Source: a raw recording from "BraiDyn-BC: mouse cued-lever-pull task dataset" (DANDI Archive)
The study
25 water-restricted, head-fixed mice trained over 15 sessions to pull a lever with the right forelimb within 1 s of a tone and hold it for water. The collection was made to relate cortex-wide activity to movement and learning; this recording was not chosen for its content.

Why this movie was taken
It is one excerpt of training day 9, awake male VG1-GC#78 (VGluT1-Cre::Ai162, 210 days). GCaMP6s in excitatory neurons reports population calcium, not single cells, through the intact skull. Olfactory bulbs top, visual cortex bottom, left hemisphere left. Left panel: blue-excited fluorescence, fixed contrast. Right panel: blue minus violet dF/F against each pixel's 25th percentile in this clip, -8.2% (black) to +38.3% (white); some blood-flow signal may remain on vessels. Clip 0-59.4 s, 199 frames about 0.3 s apart, each averaging 9 raw frames, so fast events blur. Spatial scale not recorded. Tones (0.2 s): 3.9, 8.8, 13.3, 20.5, 37.6, 41.7, 49.9 s. Water: 13.6, 42.0, 50.2 s. Lever pulls: 13.6-16.2, 16.7-17.2, 21.6-22.2, 22.6-23.6, 24.9-25.7, 28.6-29.1, 31.0-33.6, 34.0-34.2, 42.0-44.6, 46.1-46.4, 50.1-52.4, 52.9-56.5 s. Licking and body movement were also logged; the animal's body is not in view.

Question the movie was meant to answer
Does activity across the dorsal cortex change around tones, pulls, water or other movement, and if so where and when?

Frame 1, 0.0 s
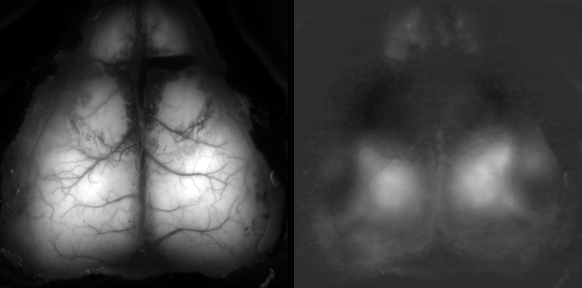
In this awake mouse's dorsal cortex, excitatory neurons driven by synaptic input fire, calcium enters, and GCaMP6s brightens, so each patch reports the summed activity of many cells and their processes, smoothed by the sensor's slow decay. Frontal motor areas lie behind the olfactory bulbs, somatosensory areas behind and lateral to them, and visual cortex at the back; thalamic input and corticocortical fibres, including callosal ones, link these areas within and between hemispheres. Pulling with the right forelimb should draw especially on left motor and forelimb somatosensory cortex, while tone, water and licking could recruit other areas or raise arousal broadly. The experiment asks which of these changes appear, and when.

The cortex is already active now, 3.9 s before the first tone and with no pull logged. Excitatory populations in both hemispheres, probably in limb and trunk somatosensory cortex, stand about 25% above their clip baseline, with arms of activity reaching anterolaterally, further on the right. Lateral frontal cortex, probably motor, sits slightly below baseline, and the posterior cortex is only weakly raised. The load sensor logs more than twice the average body movement in these first 2 s, and one lick contact at 0.2 s, so body or hindlimb movement with its sensory feedback is the likeliest driver. Which body parts moved is not logged.

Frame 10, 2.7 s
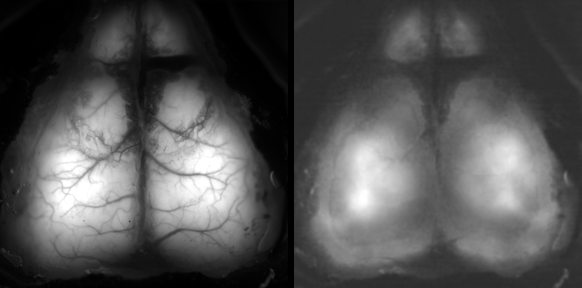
The cortex switches from a local state to a broad one, about a second before the first tone and with no pull logged, so neither task event can be the trigger. Until 1.2 s the excitatory populations in the paired limb and trunk patches stay strongly active, then they weaken by 1.8 s, modestly on the left and by about a third on the right. Within the next 0.6 s nearly the whole dorsal cortex rises on both sides, including the frontal motor areas that had been at or below baseline and the visual cortex at the back.

The peak also moves outward. Lateral cortex that had been quiet between the arms of the first pattern fills in, and by 2.7 s the strongest activity lies there, with a left posterolateral focus outshining the medial patch. This focus borders the trunk area and is probably the medial part of whisker barrel cortex or adjoining trunk cortex, driven through the thalamus by whisker or body contact. Body movement is high, 2.8 times average over 2-4 s, so the wide rise fits a movement bout with arousal, when neuromodulators such as acetylcholine and noradrenaline excite many areas.

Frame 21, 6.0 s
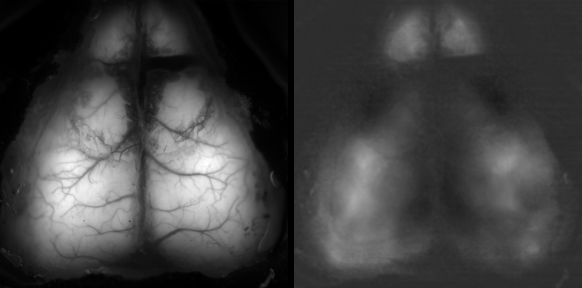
The broad cortical activation dies away while the left lateral focus outlasts it. This population, probably medial barrel or neighbouring trunk cortex, strengthens until about 3.9 s as frontal and medial areas are already weakening. Its lead over the right side supports unilateral drive, perhaps contact on the right whiskers or flank, added to a shared bilateral state.

The tone at 3.9 s therefore lands on a cortex that is already winding down, and no distinct new rise follows it. Activity instead drops quickly between 4.2 and 4.8 s, partly recovers in the lateral patches at 5.1-5.4 s, then falls again. No pull is logged, so this is a miss, and left motor cortex shows no strong recruitment. Auditory cortex lies at the lateral edge, so a small response could be missed.

By 6.0 s medial cortex is near baseline and lateral frontal cortex slightly below it, while both lateral patches remain modestly active. Excitatory firing has probably subsided as movement waned: the load sensor falls from 2.8 to 1.8 times average across this stretch, with GCaMP6s decay lengthening the tail.

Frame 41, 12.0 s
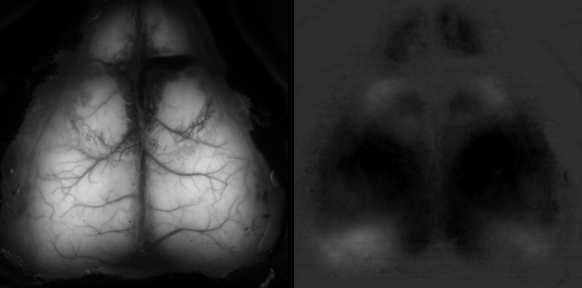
Somatosensory cortex swings from renewed activity to its quietest state so far. The decline at 6.0 s was only a pause: both lateral patches strengthen again by 6.9 s, subside by 7.8-8.1 s, and peak at 8.7-9.0 s, with a right focus, probably forelimb cortex, now standing out. That rise begins by 8.4 s, before the tone at 8.8 s, so the tone did not start it; one lick contact at 8.9 s also falls here. No pull follows, so this is another miss.

By 9.9 s both somatosensory areas have dropped below baseline; they recover to a small peak at 10.5 s and are well below again by 12.0 s. The paired loss suggests less sensory drive, with blood flow possibly deepening it. Body movement has fallen from the opening bout but stays near the session average, so the mouse is not simply still. Because baseline is a low percentile, this means low activity, not proven silence or inhibition.

At 11.4 s anterolateral motor cortex flashes on in both hemispheres, rising to about 17% for a single frame while limb cortex stays low, with no tone, pull or lick near it. Visual cortex, raised through 10.8 s, has declined by 12.0 s, most on the right. The cortex has therefore changed its regional balance rather than uniformly shutting down.

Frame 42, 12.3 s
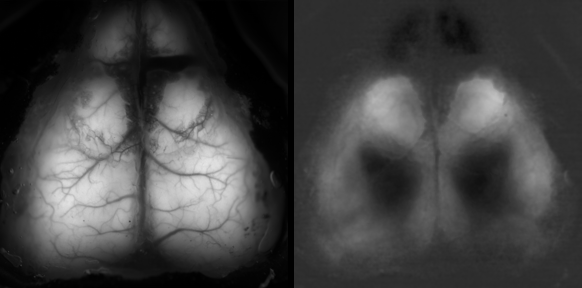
Frontal cortex abruptly switches on in both hemispheres, a full second before the 13.3 s tone and with no pull logged, so neither can have triggered it. This is the second such burst in under a second, after the briefer one at 11.4 s, and it is larger and wider. Within one 0.3 s step, excitatory populations across the frontal motor areas rise from near baseline to the strongest signal in the field, peaking anterolaterally at about 25%. Their sharp borders partly follow vessels and clearer bone, so they are not exact area limits.

Lateral cortex, probably face and whisker somatosensory areas, and a medial strip back to probable retrosplenial cortex also rise. The limb and trunk patches begin to recover but stay below baseline, while visual cortex changes little. Unlike the somatosensory-led activation at the start, this one is frontal-led. Its near symmetry argues against a purely right-forelimb command. No lick contact is logged near it, so licking at the spout did not accompany it. Whisker or face movement without contact, anticipation, or spontaneous activity shared through the callosum could explain it; in other mice, callosal coupling of the two barrel cortices is strongest in quiet wakefulness (PMC8253780).

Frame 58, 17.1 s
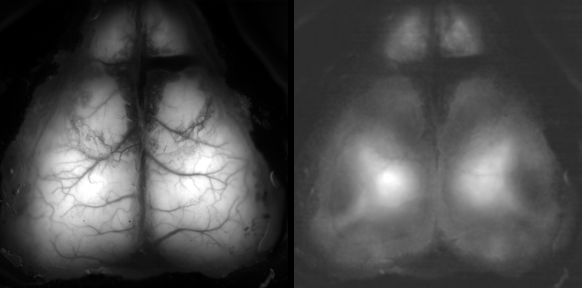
The cortex shifts from a brief frontal burst to sustained somatosensory activity during a rewarded pull. The frontal populations fall back to near baseline by 13.2 s, just before the tone, which weakens the idea of sustained anticipation; only posterolateral cortex, probably visual, stays clearly raised.

By 13.8 s, after tone, pull and water have all begun and lick contacts have started (13.5 s), both hemispheres rise broadly. These events are too close together to assign a cause, but movement, reward and arousal could all contribute. Frontal activity peaks a second time at 14.1-14.4 s and is gone by 15.6 s, although licking lasts to 15.8 s, so it follows the start of the bout rather than every lick. The paired limb and trunk patches instead strengthen through the hold, while body movement runs at 2.6 times average, as expected from posture and sensory feedback.

The right anterolateral arm, probably toward forelimb cortex, is about twice its left partner at 16.2 s, so the hold is not simply left-dominated. During the second pull, the left focus and arm strengthen by 17.1 s, fitting right-limb drive without proving it. The olfactory bulbs rise too, perhaps with sniffing, though bright vessels at 14.7 s and especially 16.8 s suggest residual blood-flow signal.

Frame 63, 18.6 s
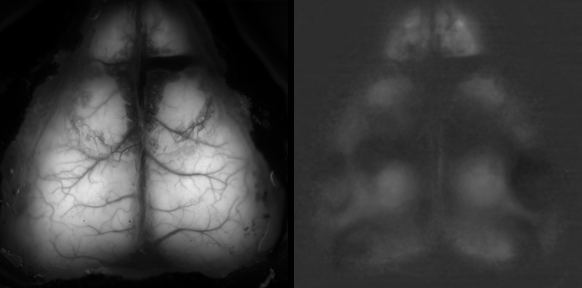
The somatosensory cortex disengages in stages after the second pull ends at 17.2 s. The anterolateral arms, probably toward forelimb cortex, fade first and are halved by 18.0 s, as expected if forelimb movement and its sensory feedback had fed them. The paired limb and trunk cores decline only slowly until 18.0 s, and the left loses its lead. They then drop steeply to a weak remnant by 18.6 s. Continued body or postural movement probably sustained them beyond lever release: the load sensor stays at 2.3 times average over 16-18 s, then falls to 0.3. GCaMP6s decay also contributes.

Frontal cortex follows a different course: it sinks to about baseline by 18.0 s, then its lateral populations rise modestly on both sides at 18.3 s as somatosensory cortex collapses. This resembles the balance at 12.0 s, so the regions may alternate as behaviour changes, here from body movement to stillness, with no lick contact logged. Visual cortex remains mildly active, while right lateral cortex dips to about baseline or just below. The olfactory bulbs stay raised, but the midline sinus has turned slightly bright, so some residual blood-flow signal may be mixed in.

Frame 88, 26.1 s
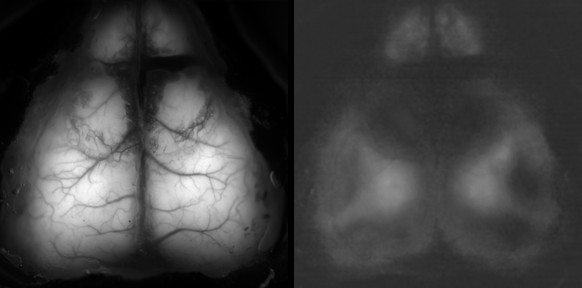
The cortex alternates again between frontal-led and limb-led states, this time around pulls without reward. At 19.5 s, a second before the 20.5 s tone, frontal motor areas surge to about 30%, the strongest frontal activity so far, with a lateral strip, probably face and whisker cortex, on both sides. By 19.8 s the surge has halved, and by 20.1 s probable forelimb cortex lies well below baseline. Body movement is only 0.3 times average and no lick contact is logged, so this state arises in a nearly still mouse. At 21.0 s, after the tone, frontal activity is weak and somatosensory cortex still low, so no broad tone response is evident.

The first pull starts about 1.1 s after the tone, apparently just too late for water, and lick contacts run from 21.7 to 23.6 s. By 22.2 s both hemispheres have risen, and by 23.7 s activity has narrowed to the limb and trunk patches. This resembles the rewarded sequence, so water is not required; body movement, 2.6 times average over 22-24 s, and its feedback are likelier drivers, with licking as a companion. The right forelimb arm is again the stronger, against a purely contralateral command. Activity is weak at 24.9 s, as the third pull begins, then the limb patches recover by 26.1 s, just after release.

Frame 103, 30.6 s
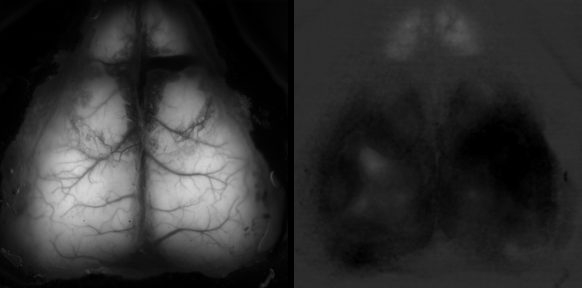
The cortex runs through the frontal-to-limb alternation again with no tone or water, so neither event is needed to trigger it. The limb and trunk patches fade by 27.0 s as the lateral frontal populations begin to rise. By 27.6 s frontal motor areas and a medial strip, probably retrosplenial cortex, are strongly active on both sides while limb cortex is below baseline. Body movement is only 0.6 times average and the next lick contact comes a second later, so this fits a quiet, spontaneous shared state or a movement the sensors miss, rather than licking.

Frontal activity then weakens, and somatosensory cortex reaches a deep trough at 28.2 s, probably from reduced drive, although residual blood-flow signal could exaggerate it. By the end of the brief pull and its lick contacts at 29.1 s, both sides have recovered only weakly, so pulling and licking need not evoke a strong cortex-wide response.

Most cortex falls below baseline again by 30.6 s, especially right lateral cortex, but a small left focus, probably forelimb somatosensory cortex, stays just above baseline while its right partner is about 8% below. This contralateral bias, 0.4 s before the next pull, could reflect right-limb movement, contact or preparation.

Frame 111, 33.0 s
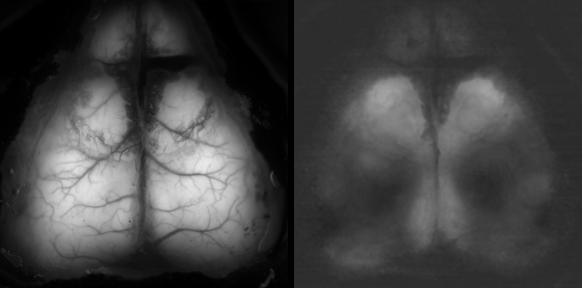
Frontal cortex dominates this unrewarded pull, while limb cortex stays largely disengaged. At 30.9 s, around the 31.0 s pull onset, frontal motor populations and a lateral strip, probably face and whisker somatosensory cortex, surge on both sides. The frame's averaging window may include the onset, so preparation and movement cannot be separated.

The surge fades during the hold, and probable forelimb and neighbouring somatosensory cortex reach a deep trough at 31.8 s, perhaps from reduced sensory drive with some blood-flow contribution. Frontal activity returns at 32.1 s, weakens, then rises again by 33.0 s with a medial strip, probably retrosplenial cortex. No lick contact is logged until 33.2 s, so only the last rise could belong to the start of licking; the others may be unmeasured face movement, fluctuating arousal or internally driven activity.

The small left focus returns by 32.4 s, consistent with right-forelimb feedback. Yet the broad limb and trunk patches remain weak, and body movement is only 0.2 times average over 30-32 s, against 2.6 in the first rewarded hold. Lever holding alone is therefore insufficient to recruit them; earlier limb-led responses probably reflected additional body movement or posture.

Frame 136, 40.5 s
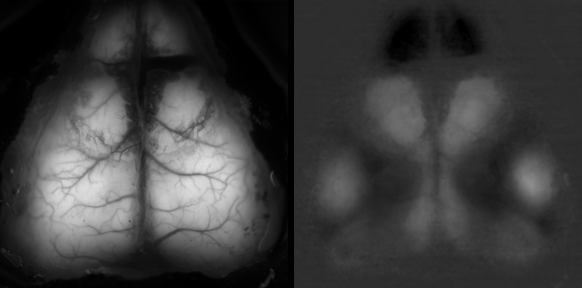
The cortex swings from a limb-led state through a deep trough into a new frontal and whisker-led one. The limb and trunk patches begin to rise at 33.3 s, as lick contacts start and before release, and are strongly active on both sides by the end of the brief second pull at 34.2 s. Their cores remain active 1.2 s after release, while the probable forelimb arms fade and frontal cortex sinks to or just below baseline. Body movement is 2.4 times average over 34-36 s, which supports wider movement or posture as the driver. By 36.6 s most somatosensory and posterior cortex is far below baseline, probably from lost drive, perhaps exaggerated by blood flow.

Frontal motor cortex surges at 36.9 s, and by 37.5 s activity includes medial frontal and probable retrosplenial cortex, so the frontal-led state is established before the 37.6 s tone. At 38.1 s frontal and lateral cortex, probably whisker barrel cortex, jump again on both sides. The tone may have amplified this one, but no pull follows until after the next tone. The lateral patches vanish by 39.3 s and return from 39.6 s without a new tone, right side leading, which argues against an auditory response. The mouse is nearly still, 0.2 times average, with no lick contact, so whisking or spontaneous shared activity is likelier. The olfactory bulbs, bright with the limb state, are now deeply depressed, perhaps from changed sniffing or residual blood-flow signal.

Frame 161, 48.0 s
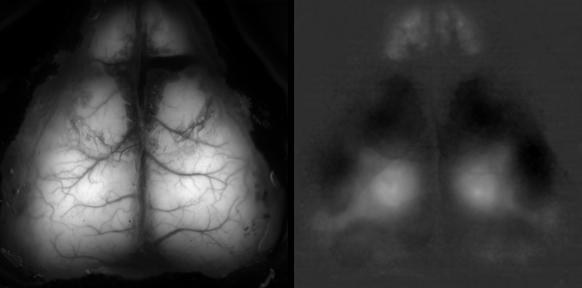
The cortex switches from the frontal-led to the limb-led state around a rewarded pull, then stays there long after release. Frontal motor and lateral, probably whisker, populations were already active at 40.5 s and are stronger at 41.7 s, around the tone. The pull and first lick contact follow within about 0.3 s, so this could include preparation or ongoing whisking rather than a tone response.

By 42.9 s frontal cortex has fallen to baseline while both limb and trunk patches are active. Their cores dip around release at 44.6 s, then regain their earlier strength by 45.0 s, so lever holding cannot explain them; body movement, 2.8 and 2.6 times average over 42-46 s, is likelier. Just after the brief second pull, the right core and probable forelimb arm grow, again ipsilateral to the pulling limb. By 48.0 s the arms weaken but the cores persist.

Frontal cortex falls from 42.0 s and lies below baseline by 43.5 s, although lick contacts continue to 44.6 s. Sustained licking therefore does not keep it raised. A small anterolateral motor rise at 46.2 s coincides with the short pull and licks at 46.1-46.4 s, so starting a movement may engage it more than continuing one. Residual blood-flow signal may deepen the trough.

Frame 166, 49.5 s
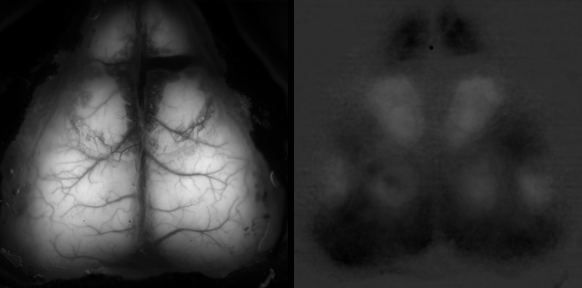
The cortex leaves the long limb-led state and returns to a frontal-led one in two steps, all before the 49.9 s tone and the 50.1 s pull. At 48.3 s small anterolateral motor populations jump from slightly below baseline to clearly active on both sides, fade by 48.6 s, then give way by 49.2 s to a weaker, wider activation reaching medially and backward. In other mouse studies anterolateral motor cortex helps plan and drive licking (PMC8285666). No lick contact is logged between 46.4 and 50.2 s, so the first step is not an executed lick at the spout; preparation, a face movement or spontaneous activity remain possible.

The limb and trunk cores fade more slowly and are near baseline by 49.2 s. Body movement has dropped from 1.9 to 0.3 times average, consistent with lost postural drive and GCaMP6s decay. Posterior cortex, probably visual, reaches a trough around then, perhaps from falling arousal or residual blood-flow signal. By 49.5 s lateral patches, probably whisker cortex, begin to rise, so the frontal and whisker-led pattern is reforming before the cue.

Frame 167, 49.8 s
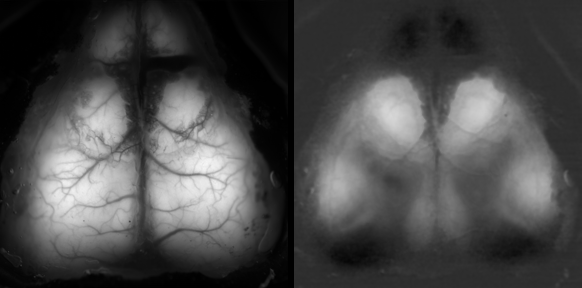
The frontal and whisker-led state ignites fully in one step, with excitatory populations in the frontal motor areas and lateral cortex, probably whisker barrel cortex, surging together on both sides. A medial strip, probably retrosplenial cortex, rises with them, while the limb and trunk patches stay near baseline and lateral visual cortex remains low. That selectivity argues against a uniform arousal response. Whisking or orienting could produce it, but so could internally driven activity shared by the two hemispheres: in other mice, callosal coupling of the barrel cortices is stronger in quiet wakefulness than during whisking (PMC8253780), and this mouse has been nearly still.

The same regions were already rising at 49.5 s, so the state began before the tone. This frame's averaging window may include the 49.9 s tone, and the 50.1 s pull and 50.2 s lick onsets follow at once, so cue and movement preparation could have amplified it. The two frontal peaks are almost equal, about 30% each, leaving no clear right-forelimb command. Similar activity accompanied the rewarded pull near 42.0 s but also followed the missed 37.6 s tone, so it may favour responding without ensuring it.

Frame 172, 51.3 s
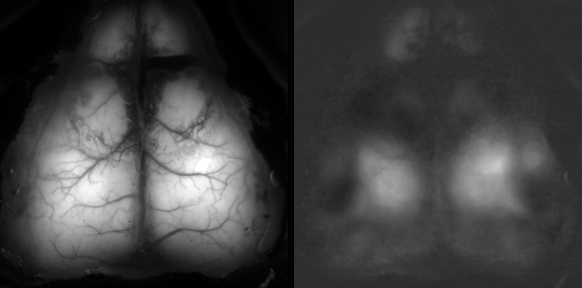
The cortex hands over from the frontal and whisker-led state to the limb-led one within about 0.6 s as the rewarded pull begins. Frontal, lateral and medial populations have already weakened by 50.1 s, around pull onset, so the surge looks tied more to preparation or whisking than to holding. At 50.4 s no region dominates, but the right forelimb area, probably, is starting to rise. By 50.7 s the paired limb and trunk patches are clearly active, and they sharpen to 51.3 s while frontal cortex sinks to or below baseline and probable barrel cortex dips, most on the left.

This repeats the 42.0 s sequence and fits bracing, limb movement and sensory feedback replacing whisking. The strongest focus is again on the right, ipsilateral to the pulling limb, so left-paw posture or support may contribute. A smaller focus lateral to it, possibly face or mouth somatosensory cortex, could reflect water contact. Bright vessels at 50.7 s show residual blood-flow or motion signal, which may also affect the raised left olfactory bulb.

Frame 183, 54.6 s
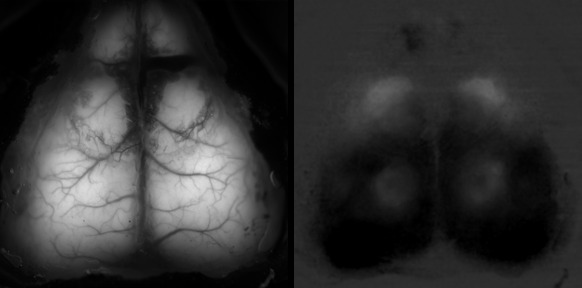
The limb-led state outlasts the rewarded pull, then collapses while the mouse is still holding the lever in its next, unrewarded one. Both limb and trunk cores stay strong through the lever release from 52.4 to 52.9 s and into the second pull at 53.4 s, while the left anterolateral arm, probably forelimb cortex, fades. Continued posture or body movement, 1.5 times average over 52-54 s, therefore explains the cores better than right-forelimb feedback does.

Between 53.4 and 54.0 s activity drops across most of the cortex, leaving only weak cores. Anterolateral motor populations rise briefly on both sides at 53.7 s, at the start of this drop, and again from 54.3 s; by 54.6 s posterior cortex, probably visual, is far below baseline. No new tone or water occurs, no lick contact is logged, and body movement falls to 0.3 times average over 54-56 s. This fits an internally driven change as the mouse becomes still while holding, with reduced sensory drive and arousal.

The olfactory bulbs brighten with the limb state and darken with its collapse, perhaps reflecting sniffing. So broad a trough probably also contains residual blood-flow signal.

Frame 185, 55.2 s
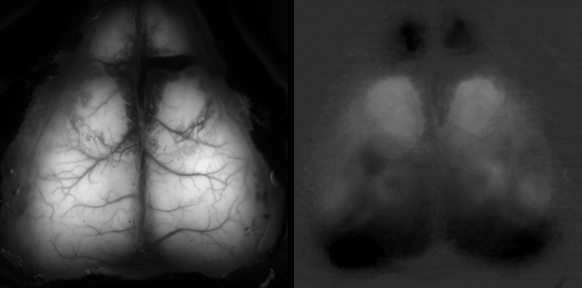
The frontal and whisker-led state rebuilds in two steps while the mouse is still holding the lever, with no new tone or water, so the cortex again changes state without a cue or reward. The first step, by 54.9 s, is small: anterolateral motor populations stay active and a compact focus brightens at the lateral edge of the right limb core, probably forelimb somatosensory cortex. Because it lies ipsilateral to the pulling limb, left-paw movement or contact is a plausible cause.

By 55.2 s excitatory activity has spread backward and medially through the frontal motor areas on both sides, and lateral patches, probably whisker barrel cortex, have risen from below baseline. The left limb core has nearly merged with its surroundings, while the small right focus persists. The order, anterolateral motor first and barrel cortex later, repeats the one before the 49.9 s tone. No lick contact is logged yet, so it could be preparation for a mouth movement, whisking, or internally driven activity. Probable visual cortex remains deeply depressed, against uniform arousal, and the lateral recovery is fast for blood flow alone, so neural activity probably contributes substantially.

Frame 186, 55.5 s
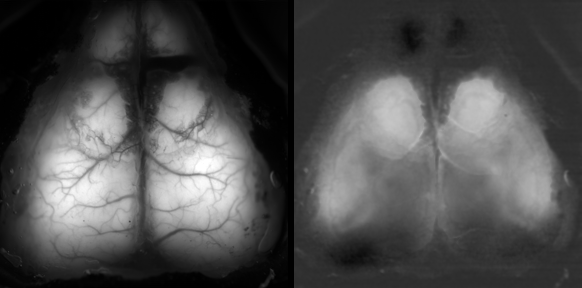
The frontal and whisker-led state ignites fully in a single 0.3 s step, late in a lever hold that began 2.6 s earlier. Excitatory populations in the frontal motor areas and in lateral cortex, probably whisker barrel cortex, surge almost symmetrically and join into a continuous band on each side. This closely repeats 49.8 s, but with no tone, water or pull onset nearby, so the cue and pull are not needed for such an ignition. Lick contacts begin at 55.6 s, within this frame's averaging window, so the start of a mouth movement may contribute; the rise had already begun at 55.2 s, which suggests preparation or an earlier face or whisker movement. A spontaneous shared state is also possible.

The step also has a broad component: the limb and trunk areas rise modestly, losing their distinct cores, a medial strip, probably retrosplenial cortex, brightens, and probable visual cortex climbs from its trough, leaving only the left posterior edge low. Arousal or the first body movement may therefore contribute more than I suggested at 55.2 s, though newly bright vessel edges indicate some motion or blood-flow signal.

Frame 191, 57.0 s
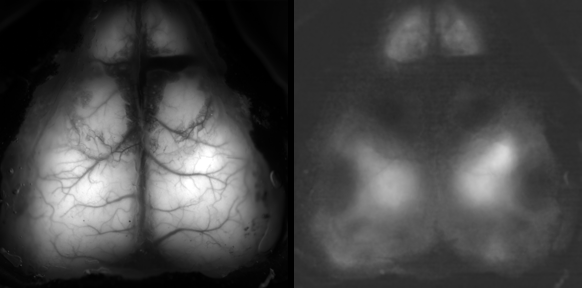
The cortex hands over again from the frontal and whisker-led state to the limb-led one, this time late in a hold, so a new tone, water or pull onset is not needed for this sequence. It coincides instead with a lick bout (55.6-56.4 s) and with renewed body movement, 2.5 times average over 56-58 s after 0.3 before. The frontal surge therefore need not reflect pull preparation in particular. By 55.8 s the frontal and probable barrel populations have weakened as the limb areas, first on the right, rise. Both limb and trunk cores are distinct by 56.1 s, before the 56.5 s release, as expected if the mouse is already moving its body.

Around and after release, the right anterolateral arm, probably forelimb cortex, becomes the strongest focus, and by 57.0 s a weaker left arm is present. This again suggests left-paw movement or support beside any right-limb feedback. Frontal cortex falls to about baseline and barrel cortex dips while the body movement continues.

The olfactory bulbs brighten mainly from 56.4 s, after the cores. Changed sniffing could excite their mitral and tufted cells, but this lag also fits residual blood-flow signal.

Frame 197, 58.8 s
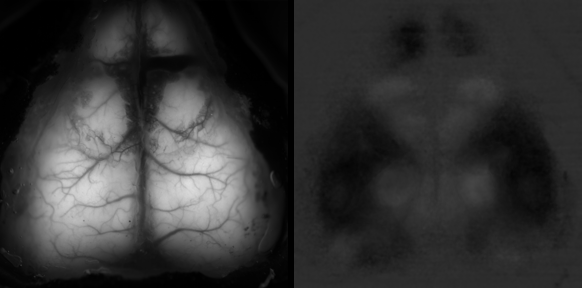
The limb-led state winds down in stages after release, with no new tone, water, pull or lick, and the frontal rise that follows stays weak. The anterolateral arms, probably forelimb cortex, and posterior cortex, probably visual, fade first, by 57.6 s. The limb and trunk cores decline more slowly and steadily, roughly halving by 58.2 s and nearing baseline by 58.8 s, the left ahead of the right. The arms-first order repeats that seen after 17.2 s. This fits paw feedback ending before postural drive as body movement falls from 2.5 to 0.1 times average, with GCaMP6s decay smoothing the tail.

Anterolateral motor populations rise on both sides by 57.6 s, while the cores are still active, and activity spreads medially and back by 58.5 s, alongside a medial strip, probably retrosplenial cortex. Unlike at 49.8 and 55.5 s, probable barrel cortex does not join. Instead it and forelimb cortex sink below baseline by 58.8 s as frontal activity weakens. Frontal and whisker activation are therefore separable.

The olfactory bulbs dim before most of the core decline, so they do not simply follow the cores; changed sniffing is possible, though blood flow may deepen these troughs.

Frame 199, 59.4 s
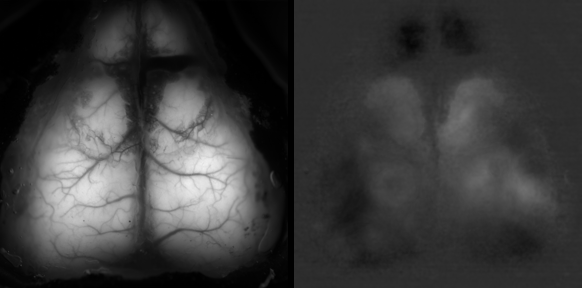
The frontal state strengthens again and probable whisker cortex now joins, but only on the right. By 59.1 s frontal motor populations have risen on both sides, and a small focus, probably in right barrel cortex, emerges from the trough. By 59.4 s it has reached about 11%, the strongest lateral activity, and spread toward the limb core, while left barrel cortex has recovered only to just below baseline. This favours left-whisker contact or asymmetric whisking over shared arousal. In my 58.8 s note, barrel recruitment looked absent; on the right it was delayed.

The right frontal peak meanwhile shifts to the medial motor strip. In other mouse work, whisker motor cortex lies medially, about 1 mm from the midline, receives dense input from barrel cortex and helps start whisking (PMC5196025), so this pair may be co-activated.

Probable visual cortex and the olfactory bulbs stay low, again against uniform arousal. The clip ends with another change after no logged task event, in a nearly still mouse (0.1 times average) with no lick contact, so a whisker or face movement these sensors miss, or internal state, is likelier than body movement.

